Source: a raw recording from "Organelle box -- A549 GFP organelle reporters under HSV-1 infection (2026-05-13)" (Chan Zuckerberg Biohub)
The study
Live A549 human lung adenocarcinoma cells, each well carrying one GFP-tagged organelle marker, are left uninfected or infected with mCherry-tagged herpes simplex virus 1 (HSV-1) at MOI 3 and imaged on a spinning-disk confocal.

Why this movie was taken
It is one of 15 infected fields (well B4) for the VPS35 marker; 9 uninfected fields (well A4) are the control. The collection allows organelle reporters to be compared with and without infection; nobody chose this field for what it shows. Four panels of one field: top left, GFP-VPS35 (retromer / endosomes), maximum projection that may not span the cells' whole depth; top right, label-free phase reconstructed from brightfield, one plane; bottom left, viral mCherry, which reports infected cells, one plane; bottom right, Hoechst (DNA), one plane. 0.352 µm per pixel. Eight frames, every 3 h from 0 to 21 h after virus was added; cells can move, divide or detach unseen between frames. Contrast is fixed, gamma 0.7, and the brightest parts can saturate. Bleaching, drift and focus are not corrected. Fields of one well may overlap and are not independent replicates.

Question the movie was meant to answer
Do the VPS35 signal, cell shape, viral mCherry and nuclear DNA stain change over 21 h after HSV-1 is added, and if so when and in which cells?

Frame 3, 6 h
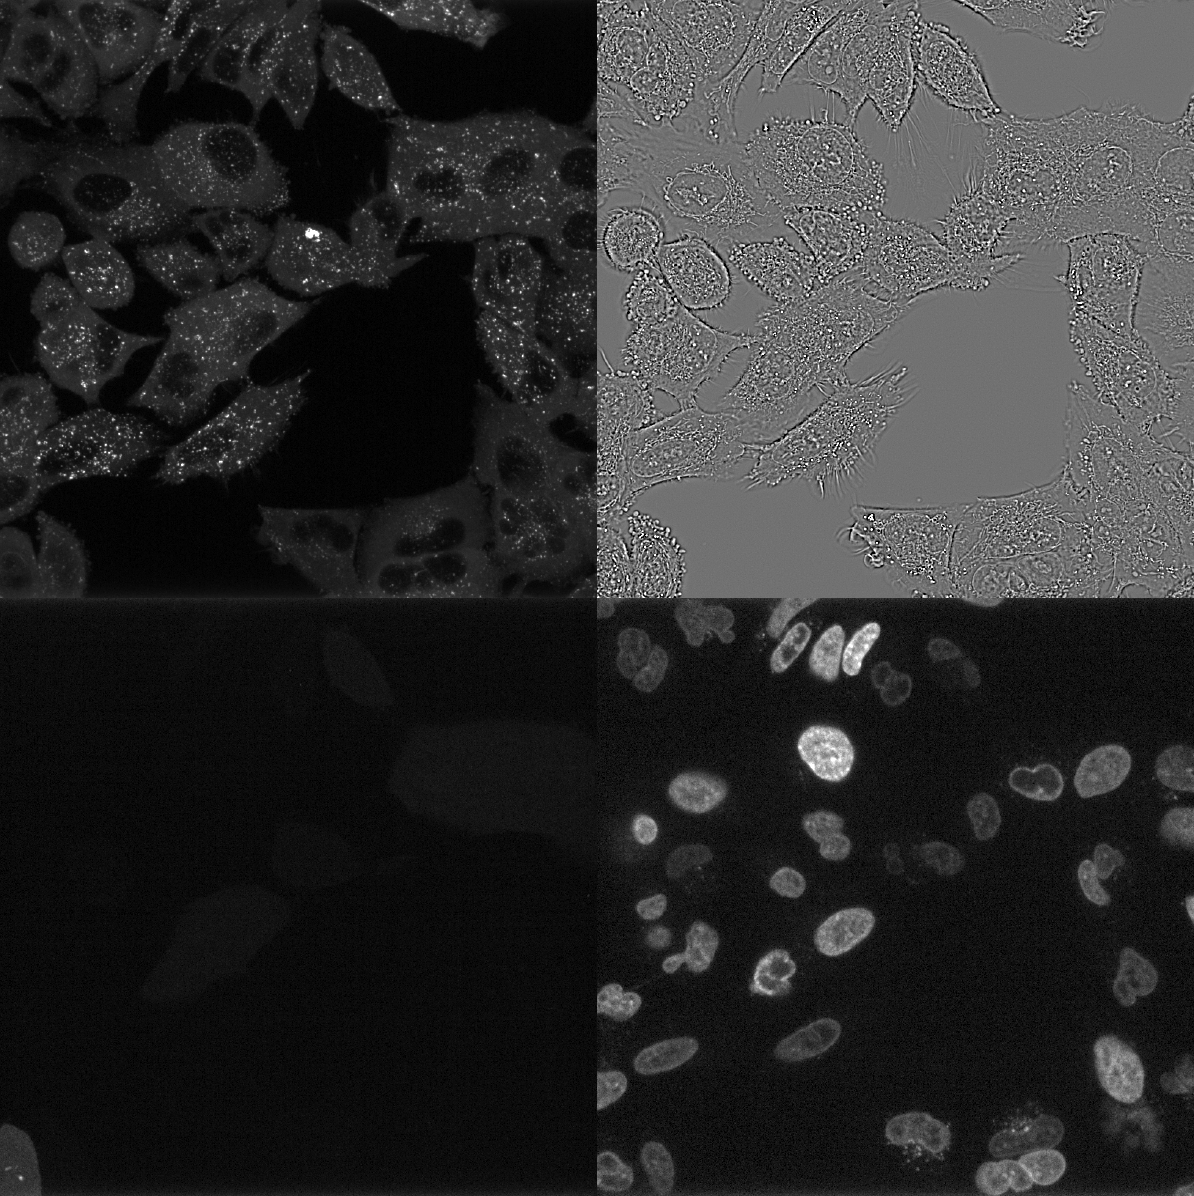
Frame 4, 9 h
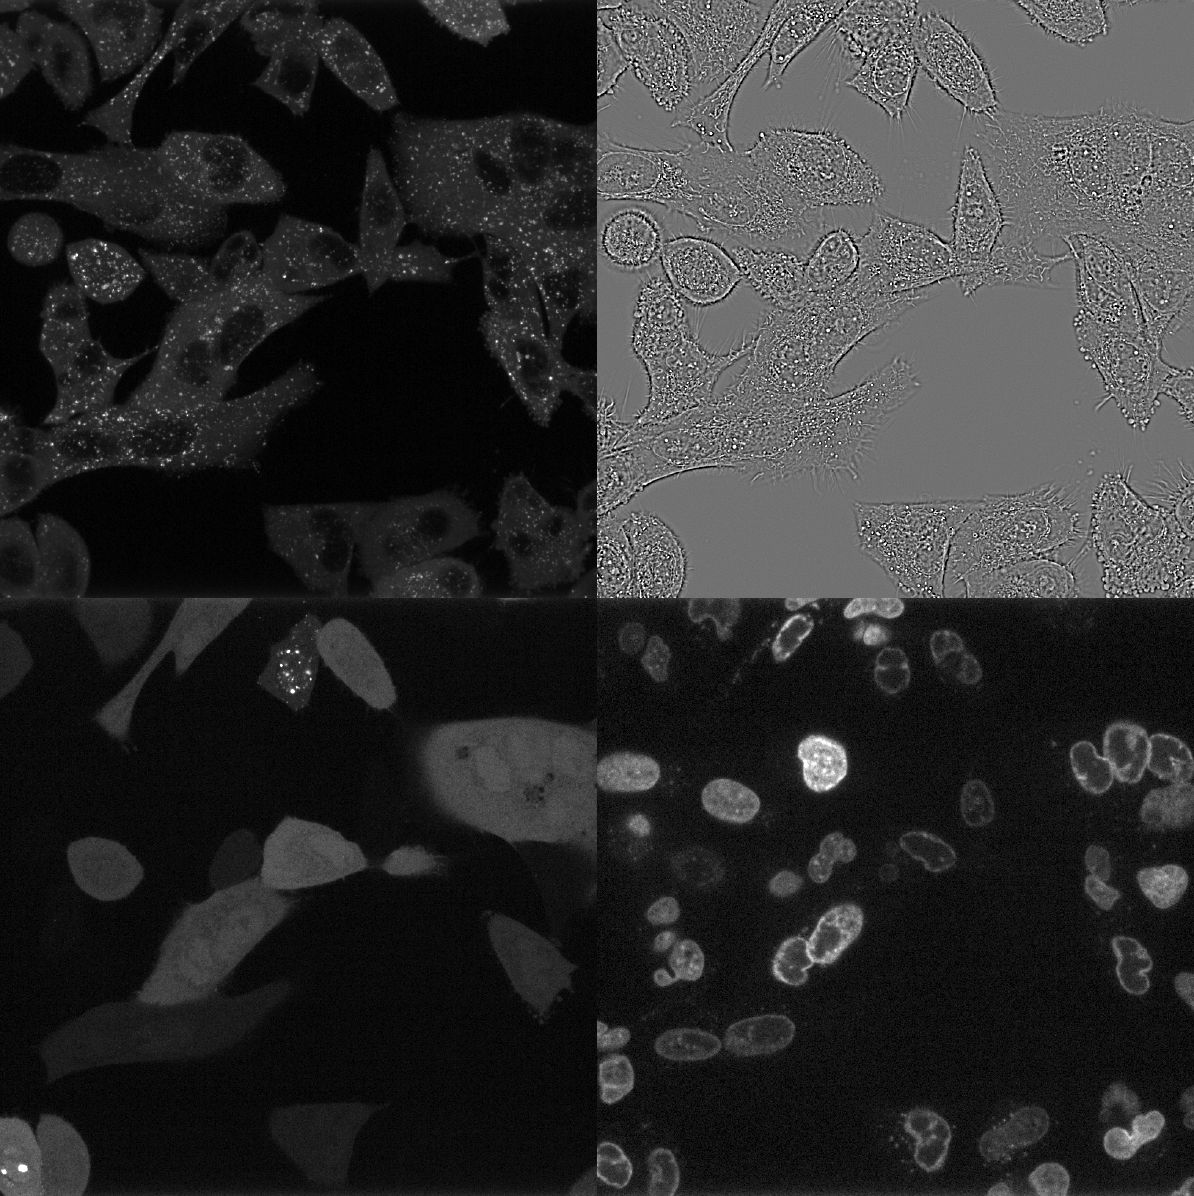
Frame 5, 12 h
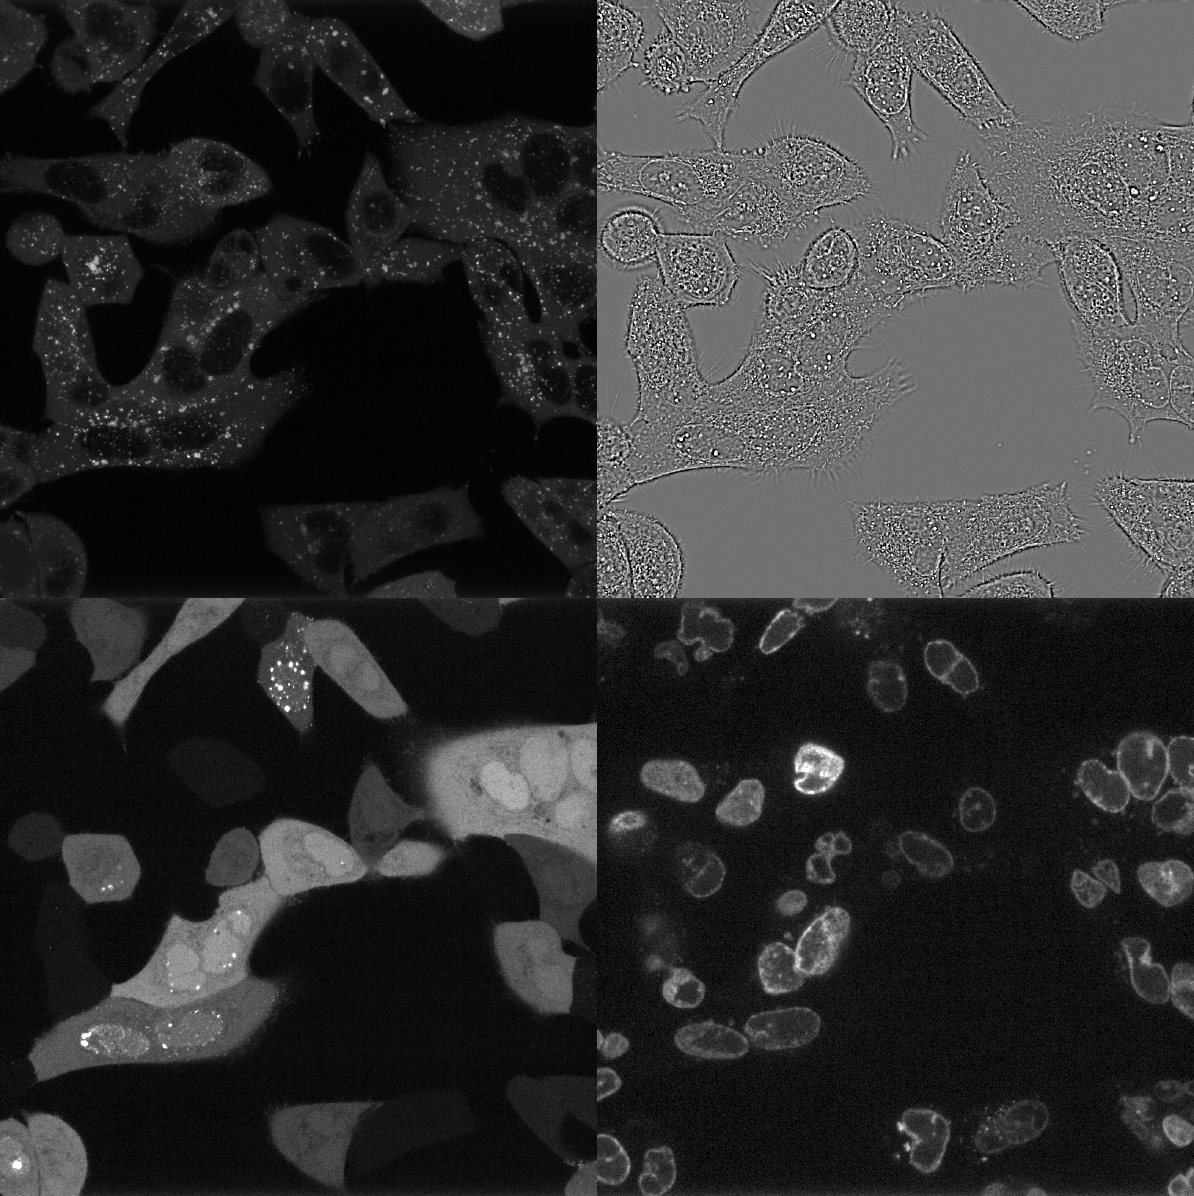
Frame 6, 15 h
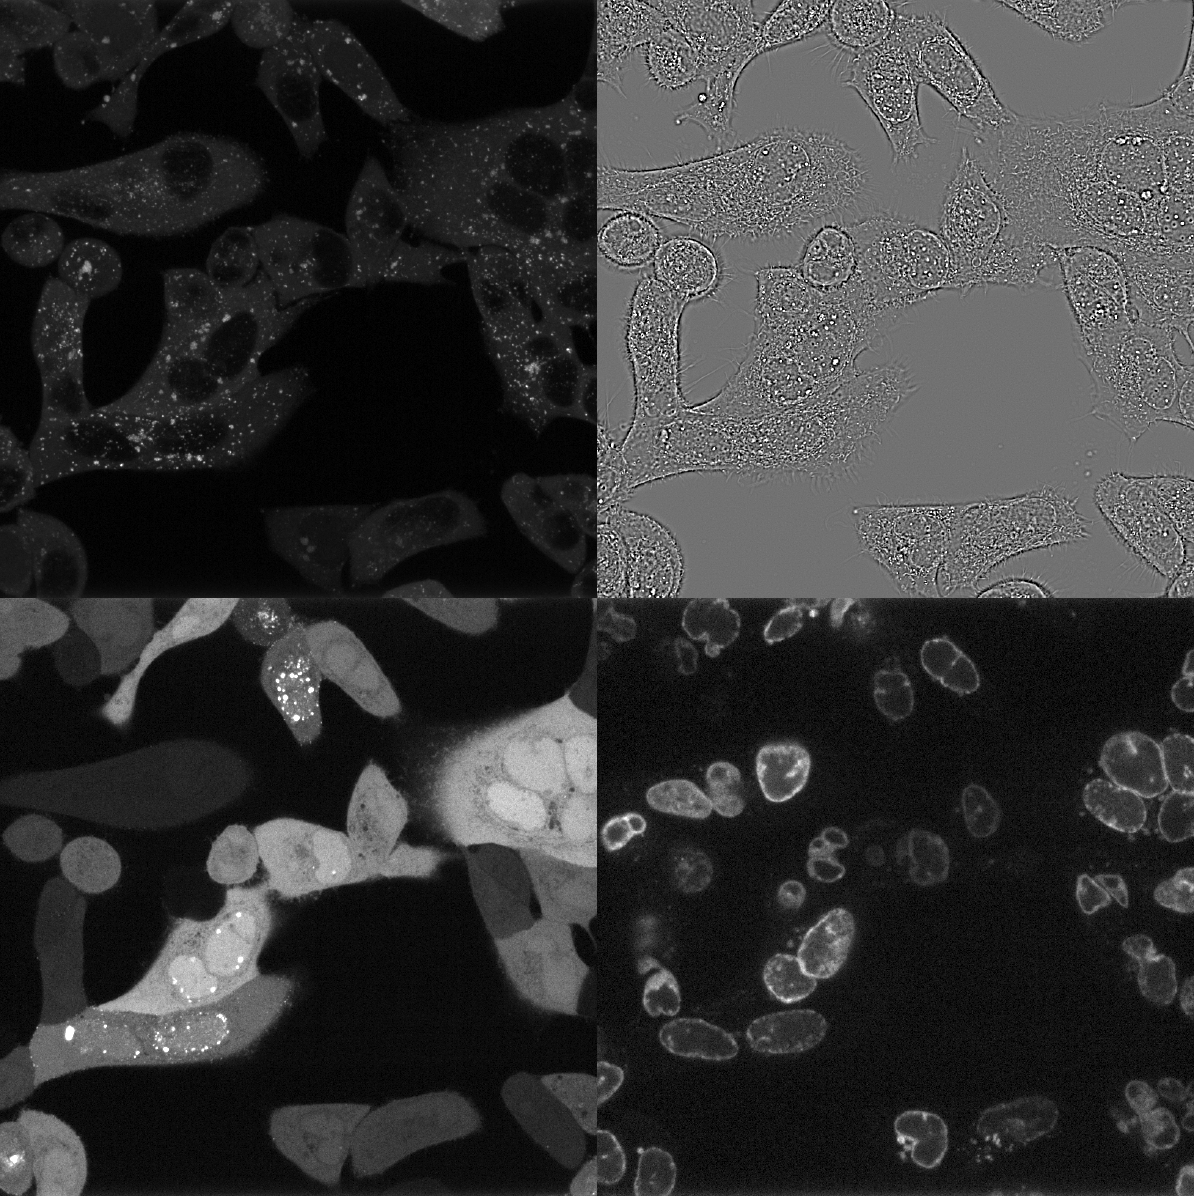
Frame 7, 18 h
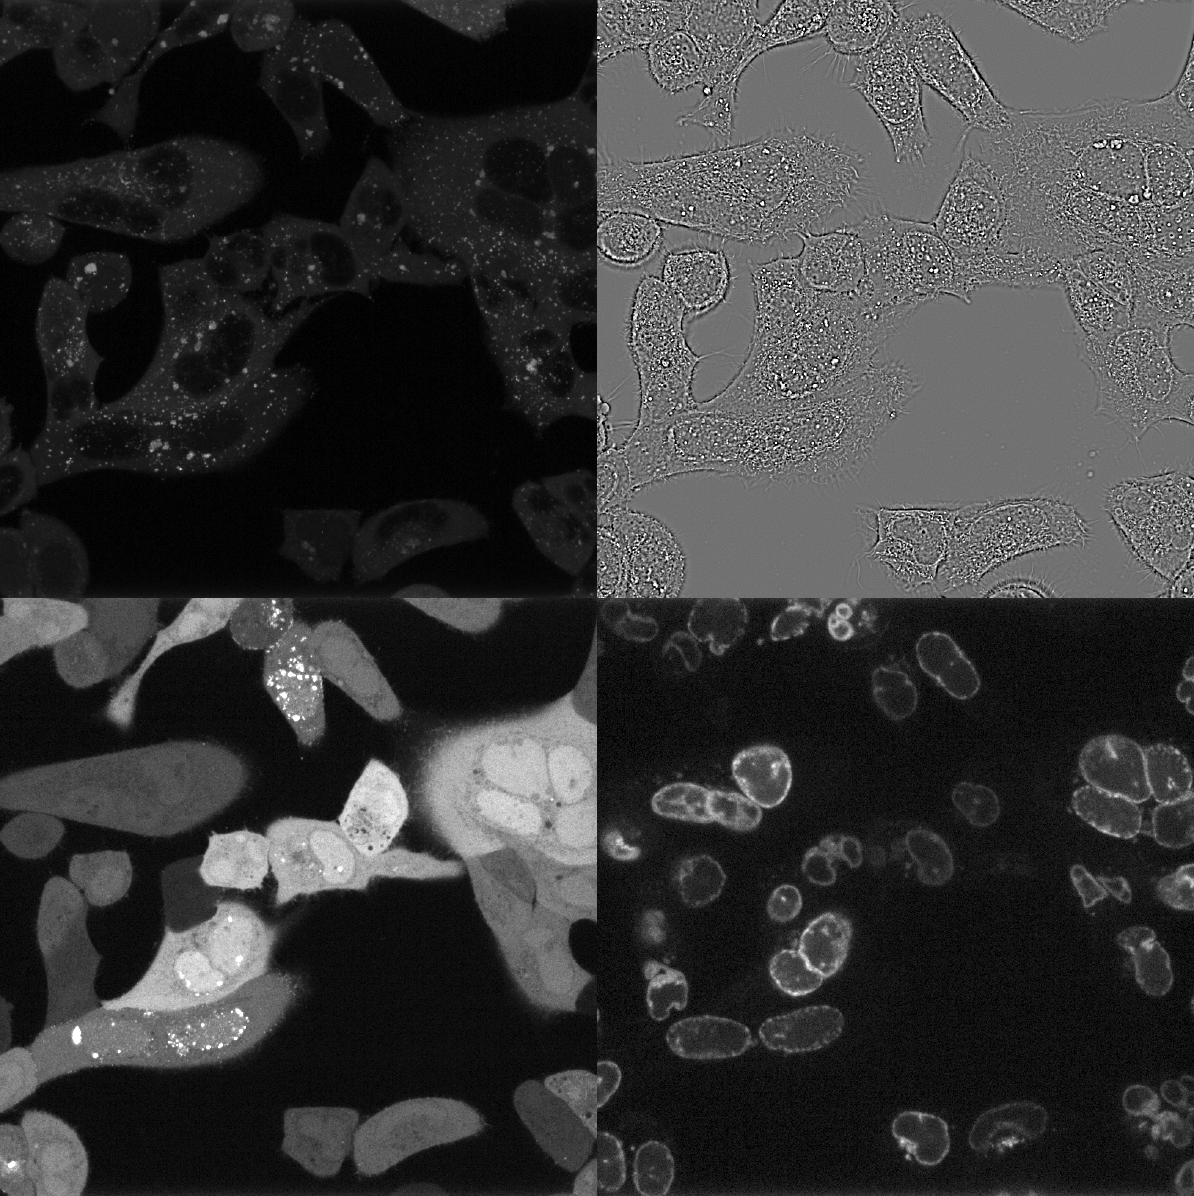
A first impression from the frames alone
Retromer puncta thin while cells retract, opposite to what shape change alone should do, and before mCherry is visible in most cells. Earlier measurements: VPS35 puncta fall from about 49 to 34 per 1,000 µm² of cell by 6 h and 21 by 21 h, with controls near 46-49, and the early fall is not clearly worse in mCherry-positive areas. Inference: cell coverage drops from 77% to 56% of the field over the movie, so retraction should crowd puncta and raise density. Multiplying density by coverage, puncta per field fall by roughly two-thirds, more than density suggests. The early timing points to something before tagged-protein expression, such as incoming particle components, immediate-early or shutoff activity, or signals from neighbours, rather than a late assembly effect. Limits: the projection may miss depth in thicker cells, crowded puncta may merge below resolution, and dimming may push puncta under threshold.

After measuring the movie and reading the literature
Retromer spots thin early in herpes-infected cells
In three fields of one herpes-infected well, the small cell-sorting dots marked by VPS35 became sparser by 3 to 6 hours, even where cells still touched and had not shrunk away, and before the virus's red label could be seen in most of the cell area; three fields of one uninfected well did not show this.

Not testable here: full depth, mock inoculum, per-cell tracking, other endosome markers. What follows is a count, with its cause left open.

VPS35 is the core of retromer, the coat that sorts cargo out of endosomes. In 3 of 3 control fields the small puncta stay nearly as dense while the sheet fills, drifting down 5-8%. In 3 of 3 infected fields they thin: from 111-112 per 1,000 µm² to 79-88 at 6 h and 53-57 at 21 h, measured relative to local cytoplasm. Against controls the change is 0.90 at 3 h and 0.79 at 6 h. The 3 h step is small, its field-by-field intervals overlap, and each group is one well.

Could the projection have made it? Retraction should crowd puncta, and shrinking the rendered pattern does raise density. More directly, areas where cells still touch lose 21-32% by 6 h, against 1-10% in controls. Cell height was not measured, so missed depth remains possible. Dimming does not alter the relative count. Sharpness at 6 h allows only about a 6% loss from blur, though spots do broaden later. Deleting known shares of spots is recovered by the counter.

The reader's field-wide figure is less safe. About three quarters of counted puncta vanish by 21 h, but overlap alone would hide roughly a fifth at 0.72 of the area, and the fixed-threshold count is lowered by dimming.

On timing, 79-95% of cell area lacks detectable mCherry at 6 h, but 96-99% is red by 18 h. A reporter that lags infection explains this without bystander signals; that is inference.

One measurement limits the word 'loss'. The share of cell area occupied by puncta barely changes to 12 h, and rises in B2, as objects become fewer and larger. Clustering is therefore a live partner to loss; later, both punctate and diffuse GFP fall.

The record reports no result. The nearest paper opened shows EEA1 and Rab4a endosomes gathering near the nucleus during HSV-1 infection; another shows translation shutoff before viral antigen is detectable. I found no report of early thinning of VPS35 puncta, in a partial literature. What is new is the marker and its early time course, for a known kind of change. EEA1, RAB11A and LAMP1 wells, full stacks and a mock inoculum would show whether it is specific to retromer.

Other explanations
1. Dimming under threshold. For: cytoplasmic GFP in main falls 19.4 to 8.7, and the 0 h image dimmed to 0.45 drops fixed-threshold counts 134 to 85, against 38 seen. Against: relative counts are unaffected by dimming yet fall. Sole cause 5%; contributor to fixed-threshold counts, near certain.
2. Projection misses tops of thicker cells. For: depth of the projection is not guaranteed. Against: the fall occurs in still-confluent areas in 3 of 3 fields, and at 3 h when coverage changed by only -2 to +7 points. But cell height was not measured. Main cause 12%; later contributor likely.
3. Blur or defocus. For: a 0.7 px blur would give the 6 h count, and some broadening occurs at 9-15 h. Against: 6 h neighbour-pixel ratio is 0.50, against 0.49 at 0 h and 0.67 for that blur. Sole cause 3%; part of the later fall, possible.
4. Clustering or fusion into fewer larger puncta. For: main mean object area 1.8 to 2.6 µm² by 12 h; B2 1.7 to 2.9; punctate area fraction held to 12 h. Against: large objects per area rise only slightly; relative density is already down at 3 h, when mean area had risen in B13 but not in main or B2. Substantial contributor at 6-12 h, sole cause 15%.
5. Inoculum, medium or well effect. For: one well each, no mock described. Against, for the later trend: retraction, mCherry and fusion follow. For the 3 h dip alone 25%; whole trend 5%.
6. Neighbour signalling to uninfected cells. Against: only 1-4% of area stays red-negative at 18 h. 5%.
Rivals overlap, so figures are not additive.

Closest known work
Nearest: PMC7948757 (opened at passages). HSV-1 in HFF cells at MOI 3; EEA1 and Rab4a early endosomes and lysosomes gather near the nucleus from stage 2 and respread later; cells round up late. Same: stage-dependent remodelling of early endosomes. What is left as new: VPS35, in A549, with a count over time showing sparser puncta by 3-6 h, before most area is detectably red.
PMC9262197 (opened at passages): soft X-ray tomography, more and narrower juxtanuclear vesicles. Same: vesicle remodelling. Differs: local concentration rises, no retromer marker.
PMC6070287 (opened at passages): vhs-dependent translation shutoff in cells before viral antigen such as ICP4 is detectable. Same: an effect preceding the marker. Differs: measures protein synthesis.
PMC7539533 (opened at passages): time-course proteomics, most extensive host changes late; no match for VPS35, VPS26 or retromer in the text; protein tables not seen.
PMC8066283 (opened at passages): overexpressed VPS35 and D620N alter HSV-1 propagation through tetherin. Differs: effect of VPS35 on virus.
PMC8262985 (text searched): no match for VPS35, retromer or EEA1.
PMC7925104 (abstract only): vhs and transcriptional shutoff over the first 8 h.

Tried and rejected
Withdrawn from the first draft: a 'fused cell at constant area'. Its area came from hand-placed boxes, so constant area was partly my choice, and earlier frames hold different cells; the confluent-area test replaces it. The picture is illustration only.
Corrected: mCherry crop misaligned by about 7 px, fixed before any mCherry figure here. A check gave no output and was rerun as a check.
Blur was plausible and rejected as the sole cause by sharpness. Spot width by half-maximum area was too coarse.
A link between mCherry level and puncta loss: at 6 h red-negative area has fewer fixed-threshold puncta than faintly red area (main 81 v 108, B13 85 v 102) but the same relative density (80 v 80, 81 v 82); B2 has too little red area. At 12 h red-poor area is lower in B13 and weakly in main, not in B2. No claim made.
The rendering model undercounts the real 0 h picture (95 v 112 relative; a check, and 76 with a wider spot), so only its trend is used.

